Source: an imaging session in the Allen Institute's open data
# A few degrees of gaze reshape the responses of somatostatin cells in mouse visual cortex

One inhibitory neuron in this recording looked hopelessly erratic. It would answer a familiar photograph vigorously, flash after flash, and then ignore the same photograph when it came round again. The explanation lay in the mouse's eye. When the eye rested more than about three degrees to one side of its usual position, the cell gave a strong response to 95% of that picture's flashes. When the eye rested on the other side of centre, it did so to 1%.

That was the extreme case of an effect that was usually milder, about twofold in a typical cell. The somatostatin (Sst) interneurons recorded here are of a class often pictured as pooling activity over a wide patch of cortex and returning a smooth blanket of inhibition. These cells were nearly silent on a grey screen, selective among pictures, and sensitive to small shifts of gaze. Body movement and the preceding second of stimulation then scaled their responses up or down.

## The circuit and the experiment

From other work, Sst cells in the upper layers of visual cortex are excited mainly by nearby pyramidal neurons and inhibit those neurons' dendrites in return. They gather input from a wide area and have been proposed to supply surround suppression (Adesnik et al., 2012, Nature), although many prefer limited stimulus sizes when the stimulus is well centred (Dipoppa et al., 2018, Neuron). Sst cells and a second inhibitory class, the VIP cells, inhibit each other.

This session followed 17 Sst cells in one plane, 275 µm deep in the primary visual cortex of a five-month-old female mouse. The cells expressed the calcium indicator GCaMP6f. Response sizes are relative changes in fluorescence (ΔF/F), and an "event" is a large, abrupt jump in calcium, probably a short burst of spikes. Weaker responses do not count as events.

For an hour the head-fixed mouse saw one of eight natural pictures flashed for 250 ms every 750 ms, and could earn water by licking when the picture changed. She knew the pictures from 20 earlier sessions, but this was the first in which flashes were occasionally omitted. Five minutes of grey screen came before and after the task, followed by ten repeats of a 30-second film.

She worked only briefly. She caught 19 of 291 test changes, made most of her licks within one 11-minute stretch, and missed all of the last 189. The session therefore mostly shows a trained cortex viewing familiar pictures without acting on them.

Twelve cells were clearly driven by the flashes, producing more than one event a minute, and the numbers below refer to them unless stated. They reached half their peak 90 to 140 ms after picture onset, and 97% of their events in the task fell between 50 and 300 ms. Three other cells responded weakly to pictures but reliably to the film. The remaining two did something different and come last.

## Eye position matters more than arousal

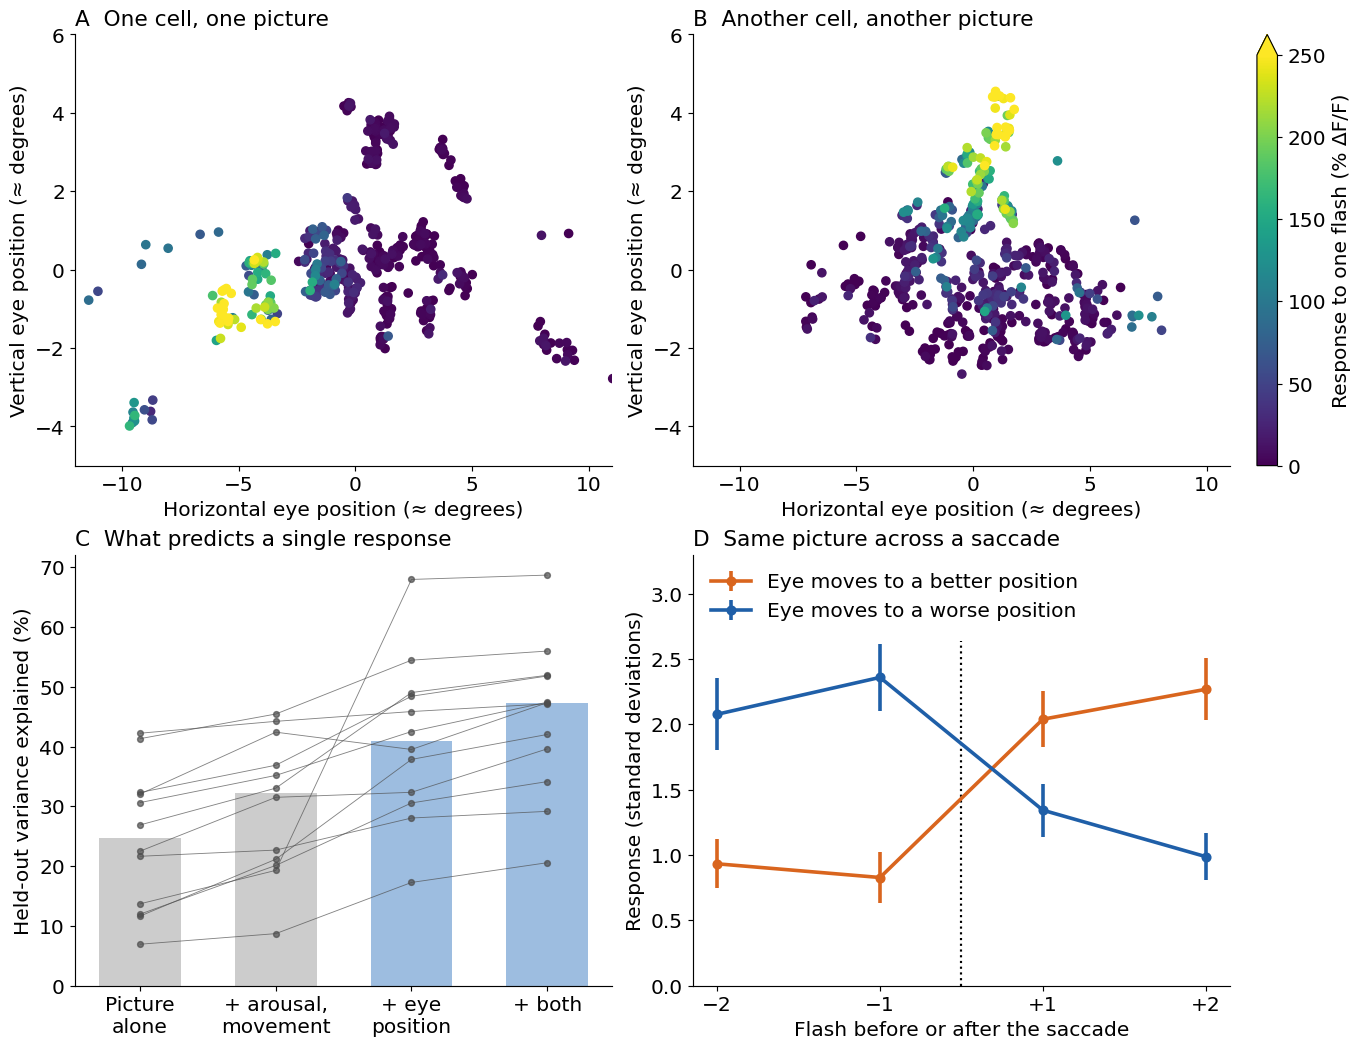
*A, B: the two clearest examples. Each dot is one flash of a single picture, placed by eye position and coloured by the cell's response. C: lines are cells and bars are medians. D: responses across saccades for which a large change was predicted from other parts of the session, with standard errors.*

The eye mostly stayed within a window about 10 degrees wide and 5 degrees high, drifting slowly between occasional saccades. (Degrees are based on a standard eye size and may be underestimates.) That small range was enough to transform some responses. The cell in panel A averaged 174% ΔF/F on one side and 3% on the other. The cell in panel B depended on the vertical axis: it produced an event on 94% of flashes in one zone and 7% in another only two degrees away at its nearest edge. The median cell answered its favourite picture twice as strongly in the best quarter of eye positions as in the worst.

Picture identity alone explained a median 25% of the flash-to-flash variance in a cell's response, judged on held-out stretches of the session. Adding pupil size, running and licking raised this to 32%. Adding eye position instead raised it to 41%, and adding both gave 47%. Eye position helped in all 12 cells, beyond anything achieved with an eye record shifted in time, and it beat arousal and movement in 11.

Saccades provided a natural experiment. In 85 clear cases the eye jumped, by a median of 6 degrees, while the same picture kept flashing. Where a cell's behaviour at other times predicted a large change, its response moved in the predicted direction in 85% of 92 instances. Most of the change was present by the first flash. Responses fell as well as rose, so a general jolt of arousal cannot account for them. The film gave an independent check: the pattern of activity across cells at a given scene correlated at 0.72 between repeats when eye positions were within 2 degrees, and at 0.37 when they were 5 or more apart.

The effect survived when the mouse was still and not licking (23% rising to 42%) and after heavier subtraction of background fluorescence. Time in the session and brain motion each added only a few points to picture identity.

The probable mechanism is retinal. A single eye-position gain applied to all pictures captured at most about half of the improvement, so the best position depended on the picture. That is expected if the eye slides particular edges and textures into and out of a receptive field. My guess is that these Sst cells inherit fine spatial selectivity from the pyramidal cells that drive them, and that a high threshold sharpens it. The calcium indicator, which under-reports weak firing, probably exaggerates the on-off appearance of the clearest cells.

Eye position explained only about a fifth of the fluctuation that cells shared, and left them as tightly coupled as before. Their mean pairwise correlation was 0.29 after allowing for the picture and 0.30 after also allowing for gaze. Something else moves the cells together.

## On a grey screen, the cells fall nearly silent

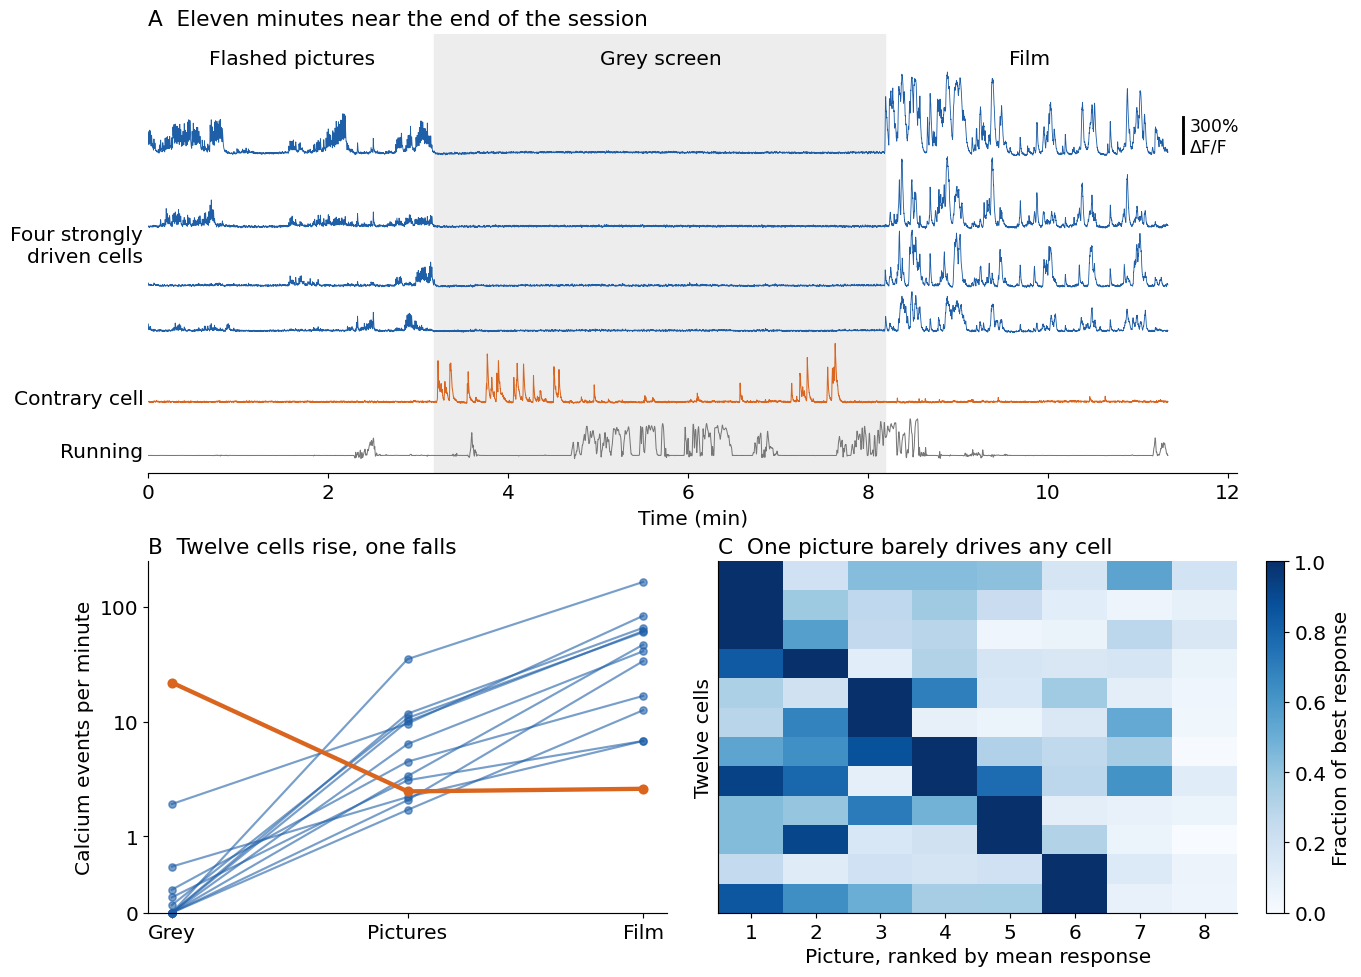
*A: activity across the end of the task, the grey screen and the film. B: event rates, on a scale that is logarithmic above one. C: mean responses to the eight pictures.*

On the grey screen the driven cells averaged 0.26 events a minute, and seven of the twelve produced none in ten minutes. Flashed pictures raised the mean to 8.4 a minute and the film to 50, falling from about 90 in its first two repeats to 26 in its last. Every one of the twelve was more active in the film than in the task. The difference held when the mouse was stationary, at 44 against 7 events a minute. The film is continuous whereas pictures fill only a third of the time, but peak responses were larger in the film too. The task mostly used the lower part of these cells' range.

Running could not substitute for a pattern. In 115 seconds of running in front of the grey screen, the twelve cells produced one event between them, and their fluorescence rose by only about 1%. This differs from Dipoppa and colleagues' finding that running raises Sst activity on a grey screen, although a low, steady firing rate could have gone undetected here.

The silence fits the report that Sst cells respond only to high contrast (Millman et al., 2020, eLife). They probably need substantial pyramidal activity before they join in, so that strong bursts of this inhibition are reserved for strong input.

## Large bursts are rare, but smaller responses are common and identify the picture

On 49% of flashes none of the 17 cells produced an event, and the average flash evoked one in 1.2 cells. The median driven cell had an event on 6.5% of flashes, and its strongest tenth of flashes carried about half of its summed response. A typical event was a jump of 38% ΔF/F, and one in ten exceeded 87%. A single cell supplied a third of all events in the task. Events also tended to come together. Five or more cells had one on 5.5% of flashes, about ten times the rate expected from independent cells with the same picture preferences.

Beneath these bursts lay many smaller responses. The median driven cell rose clearly above its grey-screen noise on about a quarter of flashes, a level that cells reached in only 1% of omissions. By that measure the average flash recruited three or four of the twelve, and only about a fifth of flashes recruited none. Recruitment was therefore graded, and much broader than the bursts alone suggest.

Six different pictures were the favourite of at least one cell, and a typical cell gave more than half its best response to only two. The cells agreed, however, about one picture. It evoked an event in any of the twelve on just 4% of flashes, against 56% for the other seven. That picture may simply have little contrast in the part of the visual field served by this patch of cortex.

This small population carried a good deal of information (panel B of the last figure). One randomly chosen cell identified which picture had just flashed 20% of the time, where chance is 12.5%. Six cells reached 51%, and all 17 reached 77%, with no plateau yet. Even on flashes with no event in any cell, the smaller responses identified the picture about 65% of the time. The code depended on gaze. A readout learned with the eye on one side scored 79 to 84% on that side, but only 51 to 56% with the eye about 7 degrees away. Different pictures, and different views of one picture, thus recruit different mixtures of inhibitory cells.

## The second flash of a new picture is the strongest

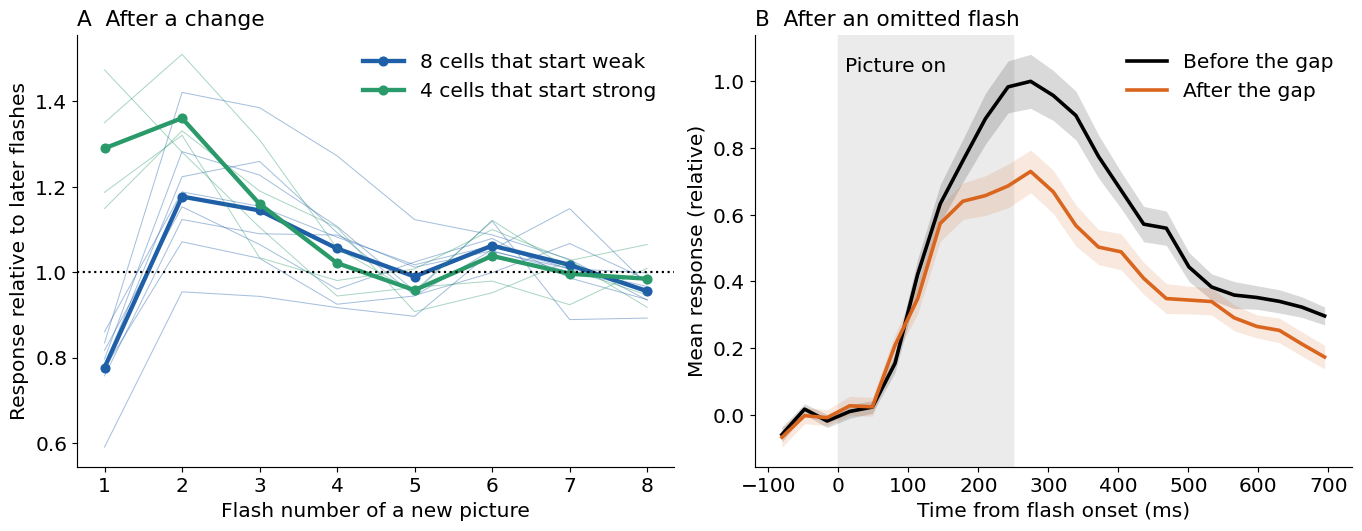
*A: responses to successive flashes after a change, relative to the fifth to tenth flashes. Thin lines are single cells. B: the mean response before and after an omission, with standard errors and with the decay of earlier calcium removed.*

A change of picture is the event the mouse was trained to detect, yet the population response to it was no larger than to a well-repeated flash (0.94 times). The peak came one flash later, at 1.23 times the settled level (95% interval 1.14 to 1.33), and faded by the fourth or fifth flash.

The average hides two behaviours. Eight cells started weakly, at 0.77 of their settled response, and rose to 1.17 on the second flash. Four started strongly, at 1.29, stayed high for one more flash and then declined. Each cell kept to its side of this divide in alternate trials, in both halves of the session, and when the mouse was still. Licking and reward are therefore not the cause. Sst cells with opposite forms of adaptation have also been seen with sustained high-contrast stimuli (Heintz et al., 2022, Nature Communications).

The size of the first response tracked the cell's own recent activity. Among the eight cells, the first response to an effective picture was 0.56 of the settled level if the preceding flash had driven the cell weakly, and 1.07 if it had driven the cell well. Passing changes of state may inflate that gap, which narrowed to 0.53 against 0.76 when changes were sorted only by which picture came before. The other four cells showed the same dependence from a higher starting level. Activity seems to prime a cell for the next flash, even when the picture differs.

Two opposing processes would produce this shape: priming that builds in one flash, and slower adaptation of the input. Excitatory synapses onto Sst cells are known to facilitate with use (for example Stachniak et al., 2023, Journal of Neuroscience), which makes them a candidate for the priming. There is a serious rival, however. Leftover calcium can make the indicator respond more steeply to the next burst, and this recording cannot separate the two. If the priming is neural, many Sst cells withhold part of their inhibition for one flash just when something new appears.

## A missing flash cuts short the next response

The driven cells did not signal the first omissions this mouse had ever met. Any of the twelve produced an event in only 5 of 188 omissions, compared with half of real flashes. The effect came afterwards. When the picture returned, the response was 29% smaller than before the gap (95% interval 18 to 39%), allowing for calcium still fading from earlier flashes. It was lower in all twelve cells, including the four that favoured new pictures, and had recovered by the following flash. Simple fatigue predicts the opposite, since a longer rest should give a larger response.

The response began almost normally, at 94% of its usual size in the first 160 ms, then flattened and reached only about 70% at its peak. VIP cells are known to ramp up during omissions of familiar pictures in this task (Garrett et al., 2020, eLife), so inhibition from them is a plausible cause. But VIP activity already high at picture onset should weaken the start of the response most, and the start was largely spared. Loss of priming during the longer gap, whether neural or in the indicator, is at least as plausible. Neither account requires the Sst cells to expect anything.

## Responses swell with an action but do not foretell it

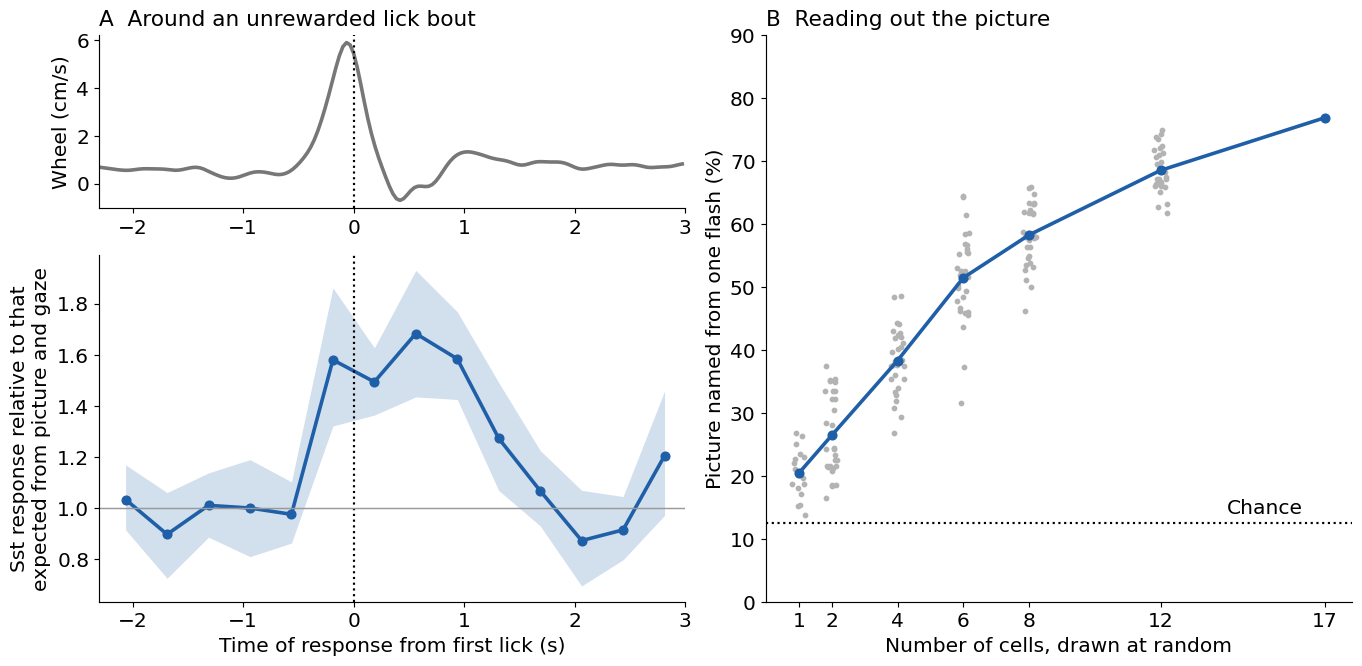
*A: wheel speed and the size of flash responses around 169 unrewarded lick bouts, with a 95% interval. B: accuracy of picture identification on held-out flashes. Grey dots are individual sets of cells.*

During her working stretch the mouse licked in a loose rhythm, with a bout about every 4.3 seconds. She was not only guessing, since licks followed 16 of the 24 changes in that stretch, where her rhythm alone predicted about five. On average a bout began with a small lunge that moved the wheel about 0.4 seconds before the first lick.

Sst responses gave no earlier warning. The population's response to one flash, after allowing for picture and gaze, predicted a lick during the next flash cycle no better than chance (0.50 on a scale where 0.5 is chance and 1 is perfect). Then, together with the lunge, responses grew. The first flash after lick onset evoked 54% more than a flash of the same picture 1.5 seconds earlier (95% interval 38 to 73%). All twelve cells showed the increase, and it had gone within two seconds. It needed neither a reward nor an eye movement. The brain shifted during lunges, but the increase outlasted most of that shift.

Running had a similar effect. For the same picture and eye position, responses were about 1.7 times as large during running as at rest, again with all twelve cells agreeing. This matches the known enhancement of Sst visual responses by locomotion (Pakan et al., 2016, eLife). Since running did almost nothing on a grey screen, movement seems to multiply visual drive, probably through stronger pyramidal input or neuromodulation. This common gain was only part of what moved the cells together: allowing for movement and pupil size as well as gaze still left a pairwise correlation of 0.25.

The cells kept most of their visual information after the mouse stopped responding. They identified the picture on 84% of flashes while she worked and on 77% during the last 33 minutes, including 63% of the changes, all of which she missed.

## One cell does the opposite

One neuron produced 218 of the 253 events recorded from all 17 cells on the grey screen. It made 22 events a minute there, against about 2.5 during either the pictures or the film. Its grey-screen transients were large, typically 225% ΔF/F, and occurred while its neighbours were quiet. On grey it preferred rest to running, at 29 against 5 events a minute, although that preference reversed during the task.

It was still a visual cell. Nearly half of its 99 bursts in the task came during runs of one picture, and 85% of those fell well into the grey gap between flashes. It also gave ordinary onset responses to a second picture. A guess is that patterned input usually inhibits it and that it fires on release. Inhibitory subtypes are known to differ in their relation to brain state (Bugeon et al., 2022, Nature), so it may belong to a different Sst subtype, or be a stray cell of another class labelled by the same mouse line.

The last 21 seconds of the recording add a caution. After the film the screen apparently went dark, as the background light fell and the pupil dilated. Three of the twelve driven cells fired repeatedly, so pictures and films were not the only things that could drive them. Four cells in all reached their highest levels of the session. One was the contrary cell. Another, the last of the 17, had produced three events in the previous 75 minutes and now produced 16. This happened only once, but it shows that a silent Sst cell may just be waiting for a condition that the experiment never offered.

## What this session suggests

In this patch of cortex, Sst activity was set first by the picture and by gaze, probably through the pattern they made on the retina, then scaled by movement and by the last flash or two. The evidence comes from 17 cells in one largely disengaged mouse, with no pyramidal or VIP cells recorded, so the mechanisms remain inferences. The firmest result is the dependence on gaze. Even with the head fixed and the picture thoroughly familiar, a small eye movement changes which inhibitory cells respond most.

